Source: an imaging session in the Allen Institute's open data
# VIP cells in V1 favour backward, downward motion, while forward motion makes the mouse step

This mouse had no task, yet she answered one stimulus again and again. When she was at rest and a screenful of dots drifted from behind her towards her nose, she took a short step on three trials out of four. The VIP interneurons of her primary visual cortex (V1) are known for following locomotion, but they barely registered those steps. They shared a preference for a quite different motion, backward and downward, in the small part of the screen that they faced. And dots in that part of the screen did almost nothing to them unless the rest was filled with dots too.

## The cells and the experiment

VIP cells are inhibitory neurons named for the vasoactive intestinal peptide they make. Other work shows that they mainly inhibit somatostatin interneurons, which inhibit pyramidal cells and inhibit VIP cells in return. Active VIP cells can therefore release pyramidal cells from inhibition. Running excites them, while large, high-contrast gratings suppress them (Dipoppa et al., 2018, Neuron; Millman et al., 2020, eLife).

Here VIP cells expressed the calcium indicator GCaMP6f in one five-month-old female, head-fixed on a running wheel. Two planes in the upper cortex of each of four areas were imaged together for 69 minutes. They held 96 distinct cell bodies with usable signals: 25 in V1 and 17, 19 and 35 in the anterolateral (AL), rostrolateral (RL) and anteromedial (AM) visual areas.

The mouse first saw small grating patches that mapped receptive fields, then full-screen gratings, a grey screen and a black screen. Then came 2,024 one-second showings of bright moving dots on black, half a second apart. The dots filled the screen uniformly, or appeared only in a central patch roughly 25° wide, or moved one way in the patch and another way in the surround. Coherence, the share of dots moving together, was 100%, 60% or occasionally zero.

"Forward" below means towards the nose and "backward" towards the tail, assuming the usual screen placement. Activity is given in units of each cell's own standard deviation (SD) over the session. A response is the change from just before the stimulus, and ± marks a standard error across trials.

## What the cells see

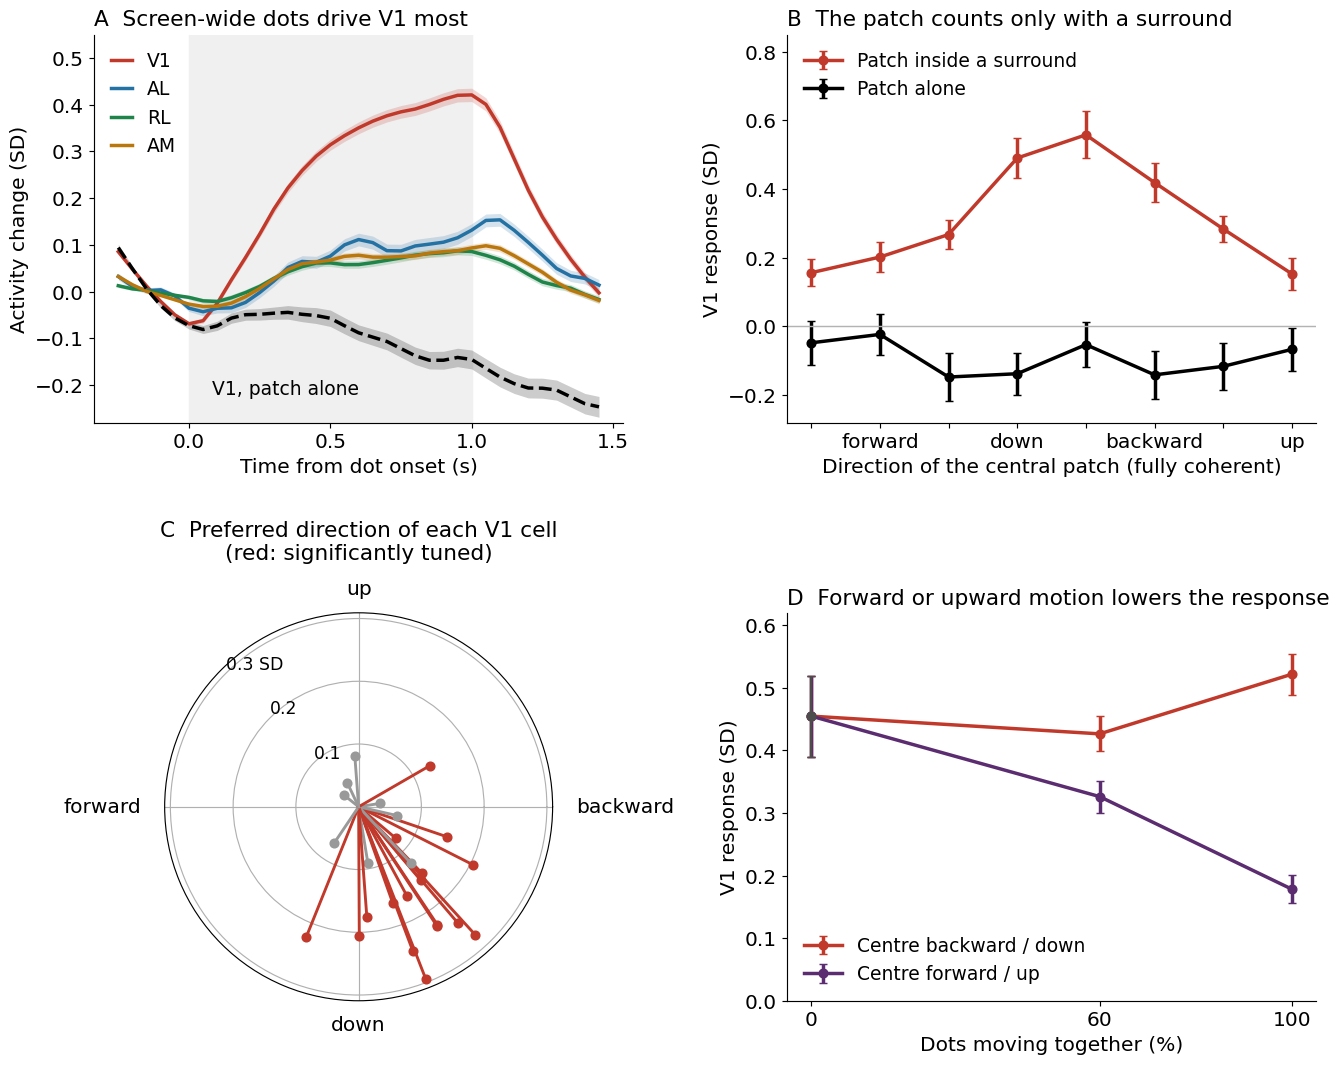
### 1. Dots lift the cells, but from a low floor

Gratings had their known effect. No cell was reliably excited by them. With the mouse at rest, 79 of the 96 cells, including 24 of the 25 in V1, were less active during the gratings than during the grey screen that followed.

Screen-wide dots, unlike gratings, evoked a clear rise (panel A). They raised activity above the patch-alone level in 23 of 25 V1 cells and in 38 of the 71 cells elsewhere. The average response was 0.35 SD in V1, against 0.10 in AL, 0.07 in RL and 0.08 in AM. V1 activity climbed throughout the second of motion, and the response did not wear out over 50 minutes of repetition. It was present with the mouse still. Stray screen light cannot account for it, since 23 V1 cells remained elevated just after the screen went black.

These rises started from a low floor, however. At rest, 76 of the 96 cells, including 19 in V1, were less active even during screen-wide dots than on that same grey screen. V1 activity under dots lay about midway between its levels during gratings and on grey, although the stimuli came in a fixed order and resting activity wandered over the session.

So dots do not simply reverse the effect of gratings. They may hold the cells down overall while each showing lifts them briefly. One guess is that dots, which lack long aligned edges, recruit somatostatin cells less well than gratings do. But the dots also brightened a black screen, and stationary dots were never shown, so part of the rise may be a response to light.

### 2. V1 cells share one preferred direction

With a surround present, 17 of the 25 V1 cells were tuned to the direction of the central patch. Only one of the 71 cells in the other areas was. The V1 cells did not divide the directions among themselves. Sixteen of the 17 had preferences within about a quarter of the circle, and the population pointed backward and 58° below the horizontal (panel C). A separate set of trials, with uniform motion across the screen, gave 63°.

Behaviour does not explain this. The patch's direction had no detectable effect on stepping. The preferred direction stayed much the same in trials without wheel movement, in trials without rapid eye movements, and in each quarter of the dot period. The tuning was also about five times stronger in the cell bodies than in the tissue around them.

The tuning seems to come more from a loss of response to the wrong directions than from a gain for the right ones (panel D). Incoherent dots, which filled the screen on only 44 trials, gave 0.46 ± 0.07 SD. Fully coherent backward or downward motion gave little more, 0.52 ± 0.03, whereas forward or upward motion gave only 0.18 ± 0.02. These cells therefore do not signal coherence as such.

Millman and colleagues found that V1 VIP cells prefer front-to-back gratings, but only at low contrast. This session shows a related bias with bright dots, tilted downward. Backward and downward is how the ground ahead slides across the eye of an advancing animal, so the cells may favour the flow that walking produces. That is a guess, since these cells looked at the middle of the screen rather than towards the ground, and the tilt could depend on the eye's angle or on the particular spot of V1.

The agreement among cells suggests a common biased input, perhaps a local one. The tuned cells did fluctuate together from trial to trial (median correlation 0.29), and 16 of them lay in the same plane. The five cells of the other V1 plane shared no preference.

### 3. The centre needs a surround, but not a conflicting one

About ten V1 cells had receptive fields that could be mapped, and most of these lay on or beside the central patch, so the patch alone ought to have been a good stimulus. It was not (panel B). V1 activity mostly went on decaying from the previous trial. Even when the previous trial had left little to decay, the patch gave 0.08 ± 0.03 SD, against 0.38 ± 0.02 for screen-wide dots. No cell was tuned to the lone patch. Across both coherences, patch direction swung the V1 response up and down by 0.12 ± 0.02 SD with a surround and by 0.02 ± 0.02 without one. The gap remained with equal numbers of trials and with the mouse still.

This is unexpected, because with gratings VIP cells prefer small stimuli (Dipoppa et al., 2018). A simple account is a threshold: the wide field supplies untuned excitation, and only then can local motion push the cells up or down. The surround also lights the screen, however, so it may act through brightness.

VIP cells have been reported to respond more when centre and surround gratings differ in orientation (Keller et al., 2020, Neuron). A difference in dot direction had no such effect here. Allowing for the separate effects of each direction, uniform and conflicting motion differed by only 0.02 ± 0.04 SD in V1, and just three of the 96 cells told them apart.

The surround's own direction mattered to 27 of the 71 cells outside V1, and to 21 after allowing for movement and pupil size. AL leaned downward and RL backward, though both leanings faded on trials without a step or rapid eye movement. AM had no common preference. Many RL and AM receptive fields lay far from the patch, so their indifference to it probably reflects where they look.

## What the mouse does, and what the cells make of it

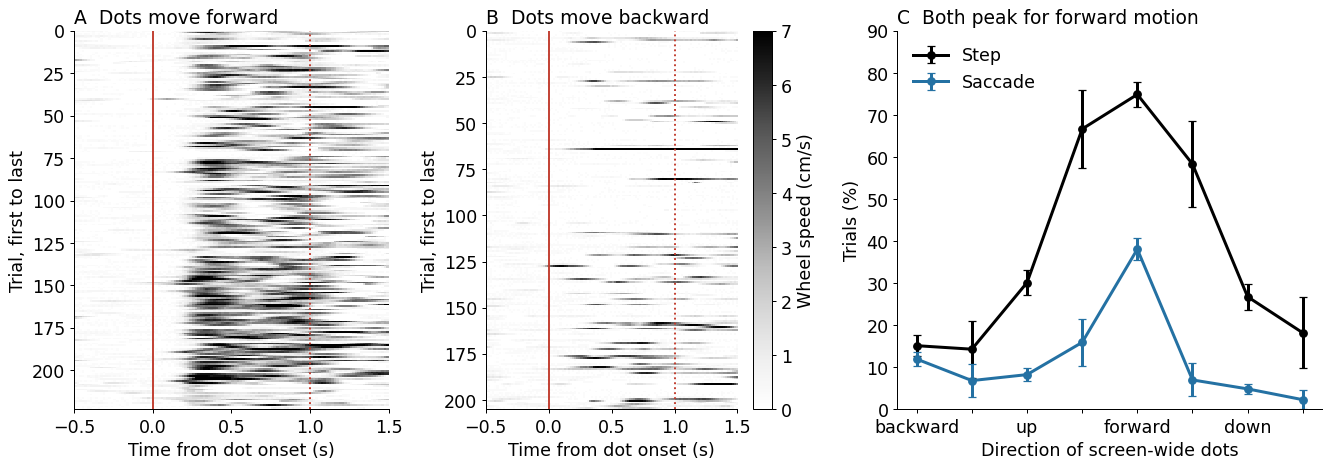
### 4. Forward motion triggers a step in about a quarter of a second

Starting from rest, the mouse moved the wheel on 167 of 223 trials (75%) when the wide field drifted forward. She did so on 31 of 205 (15%) when it drifted backward, on about 30% for vertical motion, and on 8% for the patch alone. The typical movement began 0.25 seconds after the dots appeared and covered about 3 cm. It is called a step here, although only the wheel was measured. Fully coherent forward motion triggered it more often than 60% coherence did (84% against 64%). It occurred on the very first such trials and on 63–88% of them in each quarter of the dot period, with no reward on offer.

The eye joined in. It drifted slightly with the dots. Forward motion brought a saccade, a rapid jump of the eye, on 38% of trials, against 8% for other directions. Of those saccades, 95% went against the drift. The light of a screenful of dots constricted the pupil by about a fifth from its peak, but forward motion constricted it least, leaving it about 5% wider than backward or vertical motion did.

Slow following with resetting saccades is the pattern of the optokinetic reflex, which is driven by direction-selective retinal cells through the brainstem. The step may be a matching reflex of the body. A world sliding forward is what an animal sees when it slips backward, and a forward step would correct the slip. A startle at something approaching from behind would also fit. Nothing here shows that cortex is needed for either.

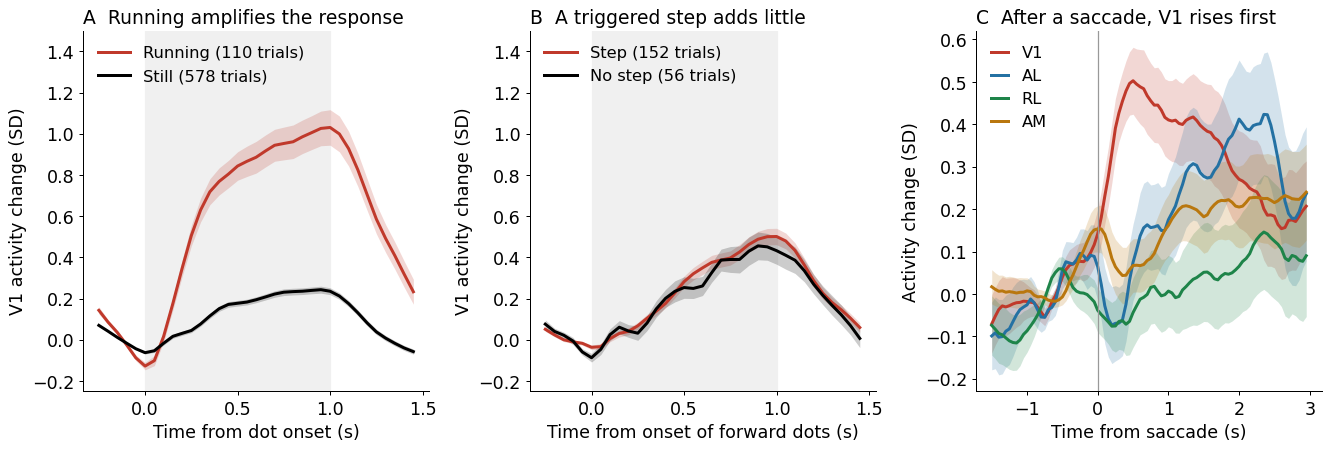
### 5. Running engages V1 cells far more than a step does

Sustained running, above 4 cm/s, raised the V1 response to screen-wide dots more than fourfold, from 0.20 ± 0.01 to 0.91 ± 0.07 SD (panel A). The response stayed locked to the dots, and running did not make the lone patch effective. The AL response grew too, from 0.06 to 0.38 SD, while RL and AM changed little.

The triggered step did almost nothing (panel B). Leaving aside the few steps that grew into runs, forward dots gave 0.37 ± 0.03 SD when the mouse stepped and 0.34 ± 0.05 when she did not. Across all directions, a step added 0.07 ± 0.02 SD in V1 and nothing measurable in the population as a whole. Limb movement alone therefore seems a weak input. The cells more probably follow the aroused state that accompanies a run, which other work links to acetylcholine from the basal forebrain (Fu et al., 2014, Cell).

Saccades went with a larger rise (panel C). After 61 saccades made against a grey background, mostly during the mapping, V1 activity rose by 0.45 ± 0.07 SD within a second, significantly so in about half of the cells. The other areas changed by 0.08 SD or less in that second, although AL and AM rose later. Many of these saccades came with wheel movement, and with the wheel still the V1 rise was only 0.16 ± 0.07 SD. During the dots a saccade added 0.18 ± 0.05 SD, about twice as much as a step. There was no rise during gratings, or after 22 saccades made with the screen almost black, where decay from the previous trial may have hidden it. The cause could be the shift of the retinal image, a copy of the motor command or a burst of arousal.

One result complicates the picture of a backward-preferring population. A forward-moving surround gave V1 cells their largest response, 0.45 SD against 0.25–0.33 for the other surrounds. Allowing for wheel movement and saccades removed most of this excess, yet a marginal 0.12 ± 0.06 SD remained on the few dozen forward trials with neither step nor saccade. Centre and surround may really have opposing preferences, or forward motion may simply alert the mouse.

## What the four areas share

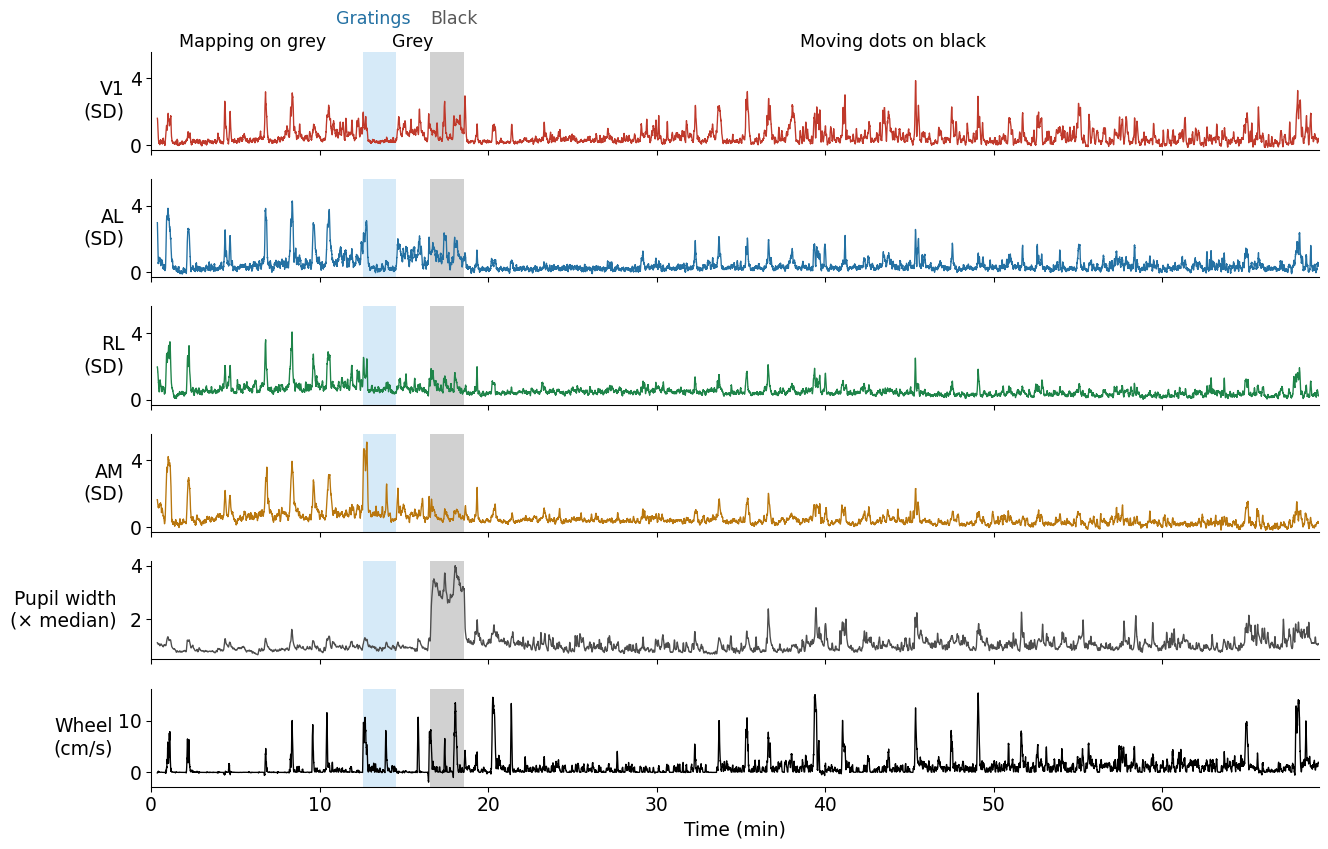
### 6. Arousal moves all four areas together, but not in fixed proportion

During the first twelve minutes, while small patches flashed on a steady grey background, 85 of the 96 cells rose and fell with the pupil and only three did the opposite. The typical cell's correlation with pupil width was 0.55, and the population's was 0.81. Bouts of movement supplied much of this, and away from them the two correlations fell to about 0.2 and 0.5. The four areas correlated with one another at 0.72–0.87, as expected of a signal broadcast across visual cortex. Pupil size itself was not the cause. The black screen widened the pupil about threefold without raising resting activity in any area.

The balance between areas then changed. In five early running bouts, the higher areas rose by 2.1 SD on average and V1 by about 1.1. In 15 bouts during the dots, the higher areas rose by only 0.7 SD while V1 rose by 1.2, although the mouse ran slightly faster. RL and AM lost about 45% of their resting brightness by the end of the session, but their responses had shrunk long before that, so fading is unlikely to be the main cause.

The dots may supply V1 with a drive that running can amplify and that is much weaker in the higher areas. They cannot be the whole explanation for the decline, however. Three bouts on blank screens just before the dots already gave small responses in the higher areas. The earliest runs may simply have been more arousing, and the fixed order of the stimuli leaves this open.

### 7. A few cells report the animal's state, while direction is hard to read

Because the cells share so much, a handful carry most of the information about state. On data held out from fitting, one randomly chosen cell predicted 21% of the variance in pupil width during the mapping on grey. Five cells predicted 54%, ten 64% and all 96 cells 73%. Five cells told running from stillness with 77% accuracy, and the whole population reached 83%, where chance is 50%.

Direction took many more. The surround's four directions were identified on 35% of trials from ten cells, 44% from forty and about 52% from all, where chance is 25%. The mouse's own wheel, eye and pupil did nearly as well, at 48%. The cells were probably not merely echoing her movements, since they still reached about 44% after allowing for wheel, eye and pupil. The patch's eight directions were barely readable even from V1, at 18% against a chance level of 12.5%. Cells that all prefer the same direction make a poor compass.

Sixteen cells responded detectably to nothing shown: ten in AM, five in RL, one in AL and none in V1. Eleven of them still followed the pupil. Only two were among the 48 cells with the cleanest signals, so most may be too dim to judge rather than blind.

## What this suggests about the circuit

In this mouse, VIP cells combined a widely shared arousal signal with a visual input that differed by area. In V1 the response to dots needed a wide, bright field, grew severalfold during running, and shrank when local motion ran forward or upward. At rest it did not lift most cells to their level on plain grey. If these cells disinhibit their neighbours as they do in other experiments, V1 would be strongly released when the animal runs and texture slides backward and downward through the cells' receptive fields.

That last step is a guess. Neither somatostatin nor pyramidal cells were recorded, the dots never depended on the mouse's movement, and the V1 result rests on 25 cells from one site. The stepping carries a firmer lesson. Even in passive viewing, the direction of a stimulus can set what an animal does, so a cell's apparent direction tuning may partly be tuning to the animal's reaction.

